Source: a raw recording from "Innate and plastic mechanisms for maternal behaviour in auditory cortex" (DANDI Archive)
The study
Isolated mouse pups emit ultrasonic distress calls, and virgin females can learn to retrieve pups while co-housed with a mother and litter. The authors imaged excitatory or inhibitory neurons in female auditory cortex during pure tones, recorded pup calls and tempo-morphed calls, asking how much call sensitivity is innate and how pup experience and oxytocin shape it.

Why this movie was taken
It is one of many recordings collected to compare responses across animals, cell types and sounds. This C57BL/6 female is a pup-experienced (co-housed) virgin; left auditory cortex, in vivo, two-photon imaging of excitatory neurons. The calcium indicator is not named; a cell brightens as calcium rises with firing. Calls with altered inter-syllable intervals were played, apparently versions of prototypical call 71b (from the session name), but sound times are not stored. One grey panel, fixed contrast (gamma 0.85), scale unknown. The clip covers 0 to 59.14 s, 232 frames about 0.26 s apart, from raw frames 1411-1644 of 2020. A 3-frame (0.8 s) running mean and spatial smoothing blur fast changes and fine detail; motion and bleaching are uncorrected.

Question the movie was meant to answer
Do excitatory neurons in this field change brightness while tempo-morphed calls are played, and if so which cells, when, and how alike across cells and time?

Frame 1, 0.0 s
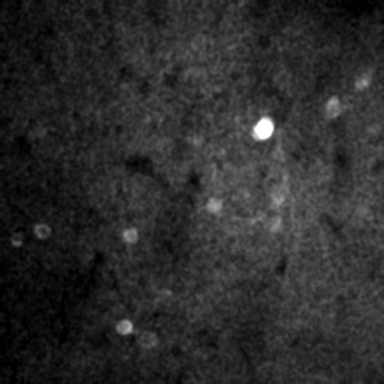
Excitatory neurons of the left auditory cortex, probably in its superficial layers, sit here in a felt of dendrites and axons that carries its own calcium signal. Sound reaches such cells through thalamic and recurrent cortical synapses; when they spike, voltage-gated channels admit calcium, the indicator brightens, and pumps and buffers then restore the resting level over roughly a second. In other work, cortical excitatory cells fire sparsely, held in check by fast local inhibition, so only a minority may answer any one call. Varying the gaps between syllables tests whether these cells, in a female that has lived with pups, accept a range of call tempos or only a narrow one.

At the start the population looks mostly quiet: about ten somata stand out from dim neuropil, and dark gaps probably mark blood vessels. The two neurons at the far left edge are rings, as expected when indicator fills cytoplasm but is kept out of the nucleus. One soma is far brighter and solid to its edges. It could be firing strongly, or be a calcium-loaded or over-expressing cell; one frame cannot decide, and its saturated display would conceal further rises. Whether the moderately bright cells are active or simply express more indicator is equally open.

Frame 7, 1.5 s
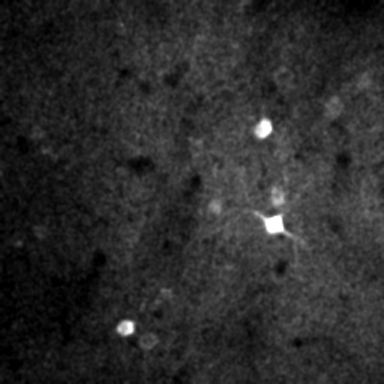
One excitatory neuron fires a strong burst, while most of its neighbours do not join it. Its soma, barely above neuropil at the start, brightens by 0.5 s, saturates by about 0.8 s and stays there. Dendrites light up with it, probably because back-propagating spikes open calcium channels along them; one branch has already faded by 1.5 s, perhaps because thin processes, with more membrane per volume, clear calcium faster. The soma directly above brightens slightly, and a lower-left neuron climbs more slowly, so activity is sparse and staggered. A call could have driven this, but so could spontaneous firing.

Meanwhile the two left-edge rings, the soma to their right and the two upper-right cells fade. This suggests that part of their earlier brightness was decaying calcium rather than just expression, though a small focal shift could contribute. The brightest soma shrinks slightly at its saturated edge, consistent with falling calcium, which weakens the idea of a permanently overloaded cell.

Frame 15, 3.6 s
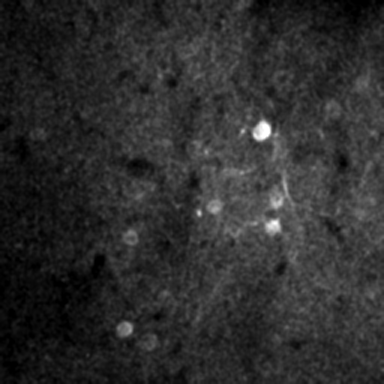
The neuron that burst is now recovering: its calcium is being pumped out and buffered faster than spikes bring it in. Its dendrites fade first, mostly by 2.6 s, while the soma stays on its saturated plateau until about 2.8 s, which supports faster clearance in thin processes. The lower-left neuron also peaks near 1.5 s and falls smoothly to a dimmer level by 2.6 s, so its activity was a brief transient too. No other soma takes over with a comparable burst.

From 2.6 to 3.3 s the tissue slides sideways and the neuropil texture beside the burst cell changes, so the plane probably moves a little as well. The brightest soma dims below saturation at 2.6 to 3.1 s and regains it by 3.6 s, perhaps partly for this reason. Movement has nearly stopped when the mid-left soma returns as a ring at 3.6 s and a dendrite segment beside the burst cell and several puncta brighten, so calcium entry may add to the change of plane. The burst cell's drop may still be partly focal, and the earlier fading of the left-edge rings is weaker evidence of calcium decay.

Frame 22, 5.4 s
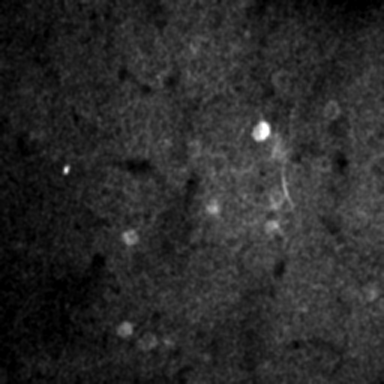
No neuron fires another burst as strong as the first, and the burst cell keeps losing calcium: its soma dims steadily to a modest patch by 5.4 s. Dendrites near it do the opposite. The long segment beside it and two roughly horizontal branches brighten together to a peak near 4.4 to 4.6 s, then fade, the horizontal ones almost completely by 5.4 s. The surrounding neuropil and vessels keep the same pattern meanwhile, so a brief calcium transient in these processes explains it better than movement. Rising as this soma falls, they probably belong to another cell; the brightest soma lies beside the long segment and is near saturation then, but a connection cannot be resolved.

The mid-left neuron brightens to a peak near 4.9 s and then eases while keeping its ring shape, probably modest firing. A compact spot at far left is faint at 4.1 s, saturated by 4.6 s and still bright at 5.4 s. Much smaller than a soma, it is perhaps a dendrite cut across or a swollen process carrying its own transient. Another spot beside the lower-left pair flashes at 4.4 s. The brightest soma finally dims along one side, so it is not fixed at saturation.

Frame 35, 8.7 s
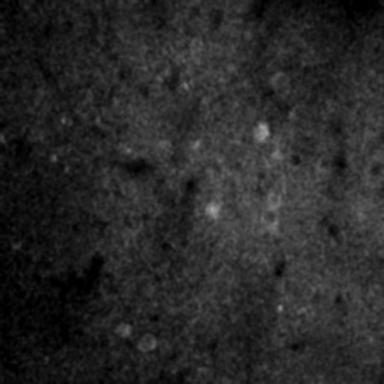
The population quiets further: no soma starts a burst, and the brightest neuron at last loses most of its signal. It leaves saturation near 6.1 s and then falls with a time constant of about 1.3 s, much as the early burst cell did. Firing that stopped, with calcium then pumped out, would do this and argues against a permanently overloaded cell; its long stay at saturation more likely reflects prolonged firing than unusually slow clearance. The mid-left neuron fades just as smoothly and is nearly lost by 7.2 s, as expected after its modest transient. The central soma brightens a little near 6.4 s and otherwise stays steady.

Brief activity now appears mainly in small processes. The dendrite beside the former burst cell and short branches near it brighten again at 6.4 s, then fade by 7.2 s. Two compact spots left of centre, bright at 7.2 s, fade in place over about a second. The neuropil and vessel pattern stays constant through both flashes, so these are probably calcium transients in dendrites or axons whose somata lie outside this plane. The tissue slides slightly only at about 8.4 to 8.7 s, after they have faded. Nothing here ties them to a call.

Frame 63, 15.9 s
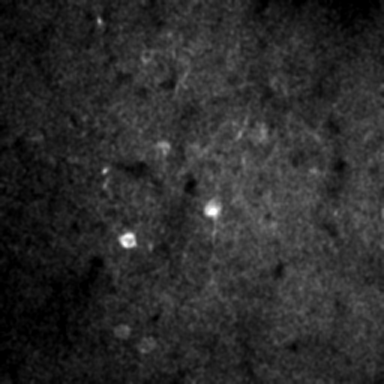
Two excitatory neurons now fire strongly, with very different lead-ups. The soma below and left of centre, which occupies the place of the mid-left neuron and is very probably the same cell, is lost through 11.0 s, returns as a ring by 11.5 s, brightens to a peak near 13.1 s, partly recovers by 14.3 s, then saturates by 15.9 s: probably two bouts of spiking. The central soma stays nearly steady until 14.8 s, then jumps by 15.1 s, with a thin dendrite lit below it, as back-propagating spikes would produce. It leads the second bout of the other cell by roughly half a second. A weaker soma above and to the left brightens by 15.9 s too, along with scattered processes. Major vessel profiles and the lower-left pair hardly change, so movement alone is unlikely to explain this. The near-coincidence hints at shared input, perhaps a call, but without sound times spontaneous network activity fits equally well.

Earlier, branches at right brighten together by 10.0 s, peak near 11.0 s and vanish by 12.3 s, while the tissue around them stays the same: probably one dendritic arbor whose soma lies outside this plane. The formerly brightest neuron keeps dimming and does not join in.

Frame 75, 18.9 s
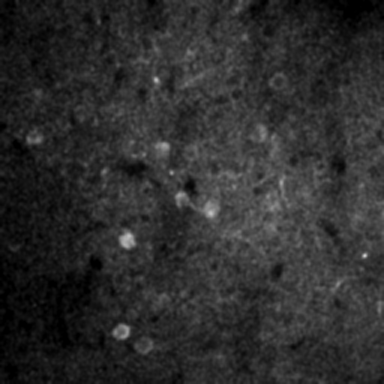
The two strongly firing neurons separate: the central cell recovers quickly, while the soma below and left probably keeps firing in bouts. The central soma loses most of its rise by 16.4 s, along with its dendrite, then holds a modest level. The other stays saturated to 16.4 s, dips at 16.9 s, brightens again at 17.4 to 17.9 s, then dims; renewed spiking fits better than one decaying transient. The soma above and left peaks slightly later, around 16.6 to 16.9 s, as do branches beside the initially brightest soma and two compact spots at left. Neuropil and vessels do not change, so these processes probably carry calcium transients. The staggering weakens the case for one brief shared input, though cells could answer the same sound at different delays.

By 18.9 s activity has moved elsewhere. The left cell of the lower-left pair brightens abruptly while its neighbour barely changes, so it is probably firing. A small soma with a process brightens beside the vessel next to the central cell within about half a second; the process runs toward that cell, but contact cannot be resolved. The unchanged tissue around it makes firing likelier than movement. A faint far-left soma also emerges.

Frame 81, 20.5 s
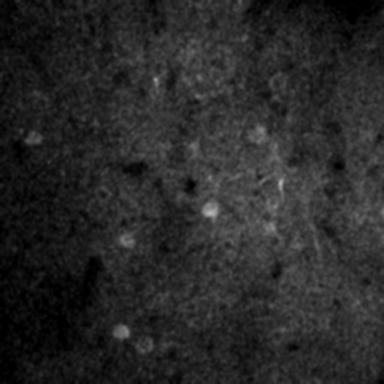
A group of dendrites beside the early burst cell probably carries a brief calcium transient while most somata recover. The long segment there, the short branches next to it and a thin process farther down and to the right brighten together, peak around 19.7 to 20.0 s and fade by 20.5 s. Some are the same pieces that lit up at 4.4 and 6.4 s, so they probably form one arbor, or several that receive common input, but no nearby soma bursts with them.

The lower-left neuron keeps rising until about 19.7 to 20.0 s, then dims, as after a short bout of spiking. The soma below and left of centre loses calcium steadily, with no further bout. The central cell brightens by 19.7 s, then slowly eases, probably through weak renewed firing.

The small vessel-side soma and its process peak just after 18.9 s and vanish by 20.5 s. Their fall over about a second, in tissue whose vessel and neuropil pattern stays constant, fits a brief somatic calcium transient better than a drift through the plane, although a slight focal change cannot be excluded.

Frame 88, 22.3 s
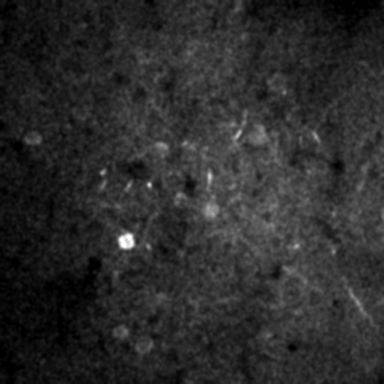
The neuron below and left of centre starts another bout of spiking, which makes it the most repeatedly active cell so far. It loses calcium until about 21.0 s, recovers slightly by 21.5 s, then climbs steeply to near saturation by 22.3 s, with only its nuclear centre still darker. The rise is far larger than in any other soma and stays in place, so firing explains it better than movement. Recurring bouts could mean repeated call responses or intrinsic excitability; without sound times neither can be chosen.

The soma above and left of centre brightens modestly with it, as it did near 16 s, while the central cell and the left cell of the lower-left pair keep dimming. The dendrites beside the early burst cell fade by 21.5 s, and a different set emerges from 21.5 s on: compact spots left of centre, branches beside the initially brightest soma and a long diagonal process at lower right. The first two sets also lit up near 16.6 s and the diagonal one near 11 s, in the same places. The tissue pattern around them does not change, so they probably carry calcium transients, perhaps from input shared with the firing soma.

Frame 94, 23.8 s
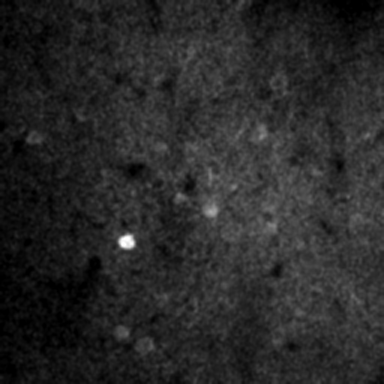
The neuron below and left of centre carries its bout through a sustained high-calcium phase and is just starting to recover. Its soma fills to saturation by 22.5 s, even over the nucleus, holds there until about 23.6 s and dims slightly at 23.8 s. Saturation hides whether it kept spiking or fired one intense burst that cleared slowly. No other soma matches it, so strong firing remains confined to one cell.

The small soma beside the central vessel brightens by 22.5 to 22.8 s, again with a process running toward the central cell, then fades by 23.8 s; the soma above and left of centre fades with it. The compact spots, the short branches and the long diagonal process at lower right also peak near 22.5 to 22.8 s and fade, mostly by 23.6 s. The tissue around these structures keeps the same vessel and neuropil pattern, so their joint rise and fall is better explained by a brief network event than by a change of plane. It could be a sound response or spontaneous. The central soma becomes slightly more distinct late on, too little to call a new burst.

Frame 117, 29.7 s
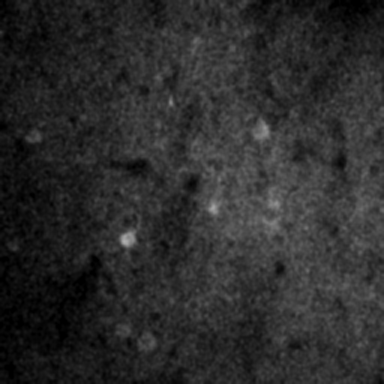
The repeatedly active neuron below and left of centre clears most of its calcium, with one small interruption, then begins another, weaker bout of spiking. Its soma falls steeply to about 24.6 s, rises slightly to 25.3 s, then falls to a dim patch by 27.6 s, as expected when extrusion and buffering outpace new entry. The left cell of the lower-left pair brightens briefly at 25.3 to 25.6 s beside an unchanged neighbour, probably a short bout of its own, and a compact spot next to that pair flashes with it. The recurrent neuron returns as a ring at 28.7 s, peaks near 29.2 s and is already fading at 29.7 s, with a thin curved process above it. Its bouts are irregularly spaced, but without sound times that excludes neither call responses nor intrinsic firing.

The tissue slides between about 27 and 29.7 s and its texture changes slightly, so the plane probably moves. That may explain the central soma shrinking to a compact spot and part of the brightening of the soma above and right of it, but the recurrent cell's threefold rise while the central soma does not gain suggests firing.

Thin, aligned processes near the right edge appear at 25.9 s, persist in part at 26.6 s and are gone by 27.6 s, perhaps one dendrite or axon carrying a brief calcium transient.

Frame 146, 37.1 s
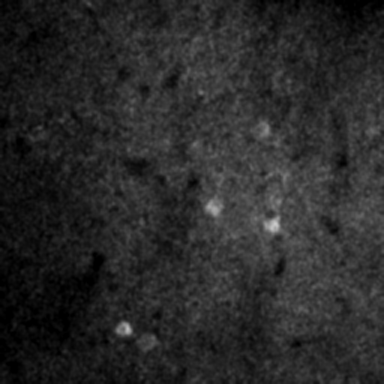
Firing passes to different cells, with two distinct time courses. The soma right of the central cell, in the same place as the early burst cell and very probably that neuron, barely stands out at 29.7 s. It brightens gradually from 31.0 s to a first peak near 34 s, dips by 34.8 s, rises higher to a second peak near 36.6 s and is fading by 37.1 s. Such a slow climb with two peaks suggests repeated spiking adding calcium faster than it is cleared, weaker than its opening burst. The left cell of the lower-left pair stays dim through 34.8 s and is bright by 35.8 s, while its neighbour barely changes, so it is very probably firing again; this rise overlaps the other cell's second peak.

The tissue slides at about 33 to 35.6 s, and its texture differs here more than anywhere else in the movie so far, so the plane has probably moved and could contribute to the slow climb. The repeatedly active neuron loses most of its signal by 31.0 s and is essentially invisible from 32.3 s; its weaker bout was brief, or it partly left the plane. The central soma broadens from a compact spot by 32.3 s and then holds steady, which looks more focal than active.

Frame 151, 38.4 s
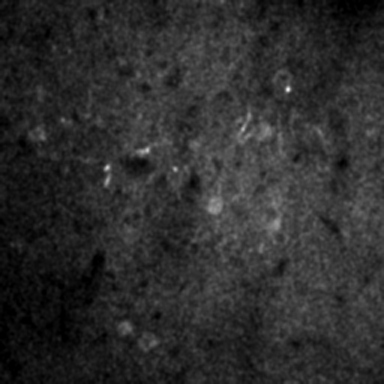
Two recently active neurons lose calcium while a set of fine processes becomes active. The early burst cell, right of the central one, and the left cell of the lower-left pair fade steadily from 37.4 s, as clearance after firing would produce. The neighbour in the lower-left pair hardly changes, while faint rings at upper right and far left become clearer.

Small processes brighten in sequence: two compact spots left of centre from 37.6 s, a punctum at the upper-right ring and paired branches beside the soma above and right of the central cell by 37.9 s, then a process along a vessel and a spot near the centre by 38.1 s. The spots and the paired branches are the same ones that lit up together near 16.6 and 22.5 s. They reach full brightness within about half a second, and the vessel and neuropil pattern around them stays the same, so they probably carry calcium transients in dendrites or axons that share a source or an input; a small focal change could still add to it. This time the soma below and left of centre and the one above and left of centre stay dim. No soma bursts with the processes, so nothing shows a population response to a call.

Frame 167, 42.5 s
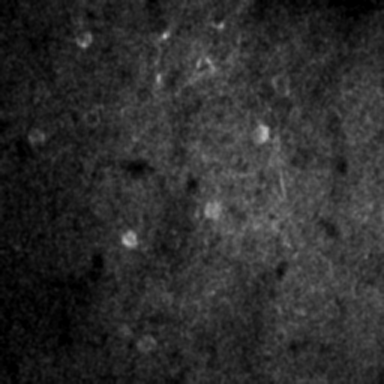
The tissue moves, and on top of this the repeatedly active neuron below and left of centre begins another bout of spiking. The fine processes of 38.4 s are mostly gone by 39.7 s. At 41.7 s the punctum on the upper-right ring and the paired branches beside the soma above and right of centre return in the same places, then fade by 42.5 s as a new set of processes appears near the top. The tissue slides steadily from 41.2 s onward and its texture changes slightly by 42.5 s, so a change of plane may contribute here, as it probably did not at 38.4 s.

The recurrent neuron emerges as a ring at 41.2 s and brightens through 42.5 s. A soma at upper left appears from 41.7 s, peaks near 42.2 s and is already fading at 42.5 s, when the one above and right of centre is brightening. Shared input could link them, but so could the shift, since the central soma also broadens from a compact spot. The left cell of the lower-left pair keeps fading while its neighbour persists as a ring, consistent with calcium clearance or partial loss from the plane.

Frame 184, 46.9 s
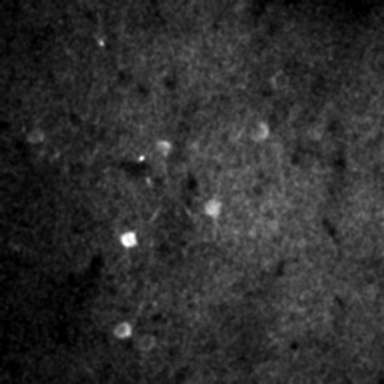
The repeatedly active neuron below and left of centre fires its clearest burst since about 22 s, with weak company at its onset and stronger company later. Its earlier brightening peaked near 43.0 s; the soma falls back to a dim ring by 44.0 s, then jumps to saturation by 44.5 s and stays there through 46.1 s, dimming only slightly by 46.9 s. So abrupt a rise in place indicates spiking. The soma above and left of centre brightens modestly at the same moment, and the compact spots at left, the branches beside the soma above and right of centre and the long dendrite below it flash at 44.5 to 44.8 s and mostly fade by 45.3 s. The tissue is still at that point, so shared input fits better than movement.

By 46.9 s, more than two seconds later, the left cell of the lower-left pair brightens while its neighbour stays unchanged, so it is very probably firing. The central soma brightens with a thin dendrite below it, and the soma above and left brightens again, the same cells active near 15.9 s. A recurring cell group or repeated sound could explain this.

Earlier, the soma above and right of centre peaks near 42.8 to 43.0 s and recovers. The upper-left soma disappears by 43.3 s and the top processes have nearly faded by 44.5 s, when movement may contribute only at the start.

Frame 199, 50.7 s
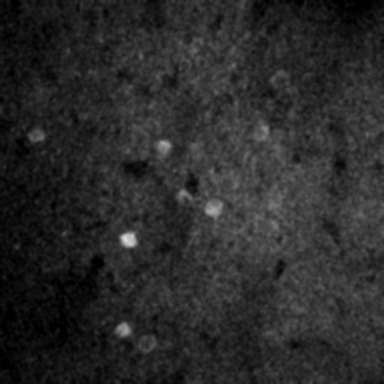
The left cell of the lower-left pair turns its modest rise into a full burst. It saturates by 47.6 s with a thin process above it lit, while its neighbour stays a dim ring, so this is spiking. The process fades before the soma, which is clearly recovering by 49.4 s and moderate by 50.7 s, again consistent with faster calcium clearance in thin processes.

The long dendrite and branches beside the soma above and right of centre also light up, peak at 47.6 s and mostly fade by 48.6 s, although that soma hardly changes. They are the pieces that flashed near 4.4 and 19.7 s, and the tissue pattern stays the same, so they probably carry a dendritic calcium transient from another cell.

The recurrent neuron dims by 48.6 s, is saturated again by 49.4 s, then declines: renewed spiking. The soma above and left of centre follows it closely and reaches its strongest transient so far, briefly saturating at 49.7 s, while the compact spots at left flash with them. Common drive is likely, but without sound times no call can be credited. The central cell peaks near 47.4 s, fades by 50.2 s and then holds, as the small vessel-side soma brightens by 50.7 s, probably through brief firing since the tissue around it is unchanged.

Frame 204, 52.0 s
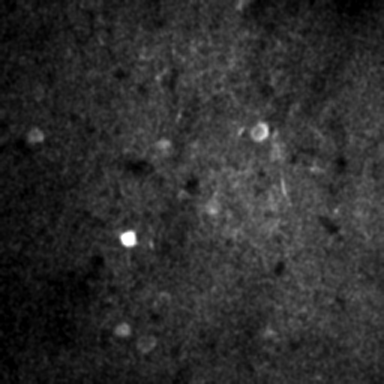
The repeatedly active neuron below and left of centre fires again before clearing its last calcium load. Its soma climbs from moderately bright back to saturation by 51.2 to 51.5 s and stays there, in place, so spikes are again adding calcium faster than pumps remove it. The soma above and left of centre dims slightly over the same period, so whatever drive the two share does not govern every bout.

The soma above and right of centre changes late: still a faint crescent at 51.5 s, it is a bright ring by 52.0 s, with calcium signal in the cytoplasm around a darker nucleus. It probably starts firing. Nearby processes and the long dendrite below and right of it brighten from about 51.5 s, as they did when this soma was bright near 4.4 s. The tissue moves only slightly and its vessel and neuropil pattern stays the same, so calcium entry explains this better than a depth shift.

The small vessel-side soma fades and the central one dims a little, consistent with calcium clearance. The left cell of the lower-left pair keeps recovering.

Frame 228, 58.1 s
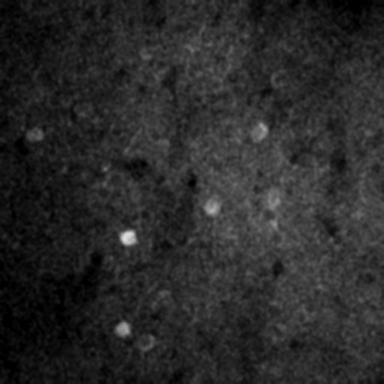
Three excitatory neurons fire on separate schedules, which argues against one shared drive. The soma above and right of centre brightens to a peak near 53.3 to 53.5 s, together with the long dendrite beside it, then recovers with a time constant of about 1.4 s to a dim patch by 58.1 s. This rise and decay in place supports real firing. The left cell of the lower-left pair dims until about 54.0 s, begins to rise at 55.0 s and peaks, saturated, at 55.6 to 55.8 s beside an unchanged neighbour, so it bursts again and then clears calcium.

The repeatedly active neuron stays saturated until about 54.5 s, its longest high-calcium phase, which implies sustained spiking. It recovers by 56.3 s, returns to saturation by 57.1 s and eases by 58.1 s, another bout. Cells could still answer different sounds or delays, but no call can be credited.

The small vessel-side soma brightens at 55.0 to 56.1 s, the central cell brightens a little with it, and both have eased by 57.1 s. The soma just above the early burst cell slowly emerges, and scattered spots flash, several in places where they flashed before. The tissue pattern stays constant, so most of this is probably brief activity and not a change of plane.

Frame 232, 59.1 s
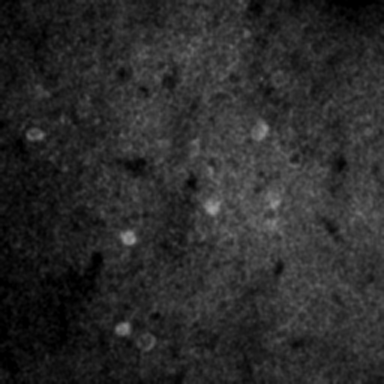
The two recently active neurons recover together, and no other soma starts a burst. The repeatedly active neuron loses calcium steadily from 58.1 s to a moderate level at 59.1 s, its darker nuclear centre showing again, and the left cell of the lower-left pair fades alongside it. Both stay in place while the neighbouring ring hardly changes, so extrusion and buffering outpacing spike-driven entry is the likeliest cause. The central soma and the one above and right of it hold nearly steady.

The far-left soma turns from a filled patch into a clearer ring by 58.9 s as a faint process above the lower-left pair disappears; a small focal change could do this, but the tissue does not visibly move.

Across the clip, a few excitatory neurons fire strongly and repeatedly, mostly on separate schedules, while most stay quiet. The clearest exceptions are the repeatedly active neuron and the weaker soma above and left of centre, which often brighten together. That fits sparse cortical activity, but call responses and spontaneous firing remain inseparable without sound times.

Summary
Excitatory neurons of the auditory cortex receive thalamic and recurrent cortical input; their spikes admit calcium through voltage-gated channels, then buffers and pumps clear it. In this movie a few cells fired strongly while most stayed dim. One neuron burst at 0.5 to 2.8 s, its dendrites recovering before its soma, and very probably fired again near 34.1 and 36.6 s. The initially brightest soma stayed mostly saturated to about 6 s, then lost its signal with a time constant near 1.3 s; it brightened again near 43 and 53.4 s. The neuron below and left of centre, present at 0.0 s, was the most active, with peaks near 4.9, 13.1, 16.2, 17.6, 23, 29.2, 43.0, 45, 49.5 and 57.2 s and sustained saturation at 51.3 to 54.5 s. The left cell of the lower-left pair fired near 1.5, 19.8, 25.6, 36, 47.9 and 55.7 s. Fine processes flashed in several sets that recurred in the same places, while vessels and neuropil mostly kept their pattern. Most flashes were therefore probably calcium transients in dendrites or axons. Tissue movement is evident mainly near 3, 29, 33 to 36 and 41 to 43 s.

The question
The movie answers this partly. Excitatory neurons do change brightness: the 15.9, 23.8 and 46.9 s frames show the cell below and left of centre bright, and by 59.1 s it has dimmed. The central soma brightens clearly near 15.6 s and more weakly near 20 and 47.4 s. Cells differ in timing and in how often they fire, and bouts of one cell are irregularly spaced. Most pairs overlap only occasionally; the recurrent neuron and the soma above and left of centre are the main exception. Most somata show no strong transient, as expected from recordings in awake rat auditory cortex, where a sound typically drives under 5% of neurons strongly at any instant (PMC2214813). Whether altered call tempo drove any of this is not answered, because sound times are missing. Movement makes weak changes unreliable in the episodes named above, and saturation hides the size of strong ones.

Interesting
First, the recurrent neuron, the soma above and left of centre, two compact spots and branches beside the initially brightest soma tend to be active together, near 16.5, 22.5, 44.7 and 49.7 s. The two somata correlate at 0.62, more than any time-shifted pairing of their traces. In another tempo-morph recording of the same field they correlate at about 0.5, but in a recording with other pup calls only the fine processes keep their link to the recurrent neuron. At 38.4 s the processes flash without either soma, so they are not simply its own dendrites. Confidence in shared drive is moderate. The central soma joins only near 15.6 and 47 s, and its link is not distinguishable from chance. Repeated sounds interleaved with silence would test whether calls recruit the group.

Second, the left cell of the lower-left pair bursts repeatedly while its touching or nearly touching neighbour never does, here or in the two other recordings of this field. The difference is fairly certain; its cause could be distinct input, excitability or indicator health. Pure-tone tuning, followed by targeted recording of both cells, would separate these.

Third, a long dendrite and its branches light up near 4.5, 6.4, 20, 47.6 and 52.5 s. The initially brightest soma is bright at the first and last of these but quiet near 20 and 47.6 s, so the dendrite probably belongs to another cell, perhaps one below this plane. In visual cortex, branches of one layer 5 tuft are active together and closely follow their trunk and soma (PMC6974354). Confidence is moderate to low. Volumetric imaging with a calcium-independent marker would trace it to its soma and rule out small focal changes.

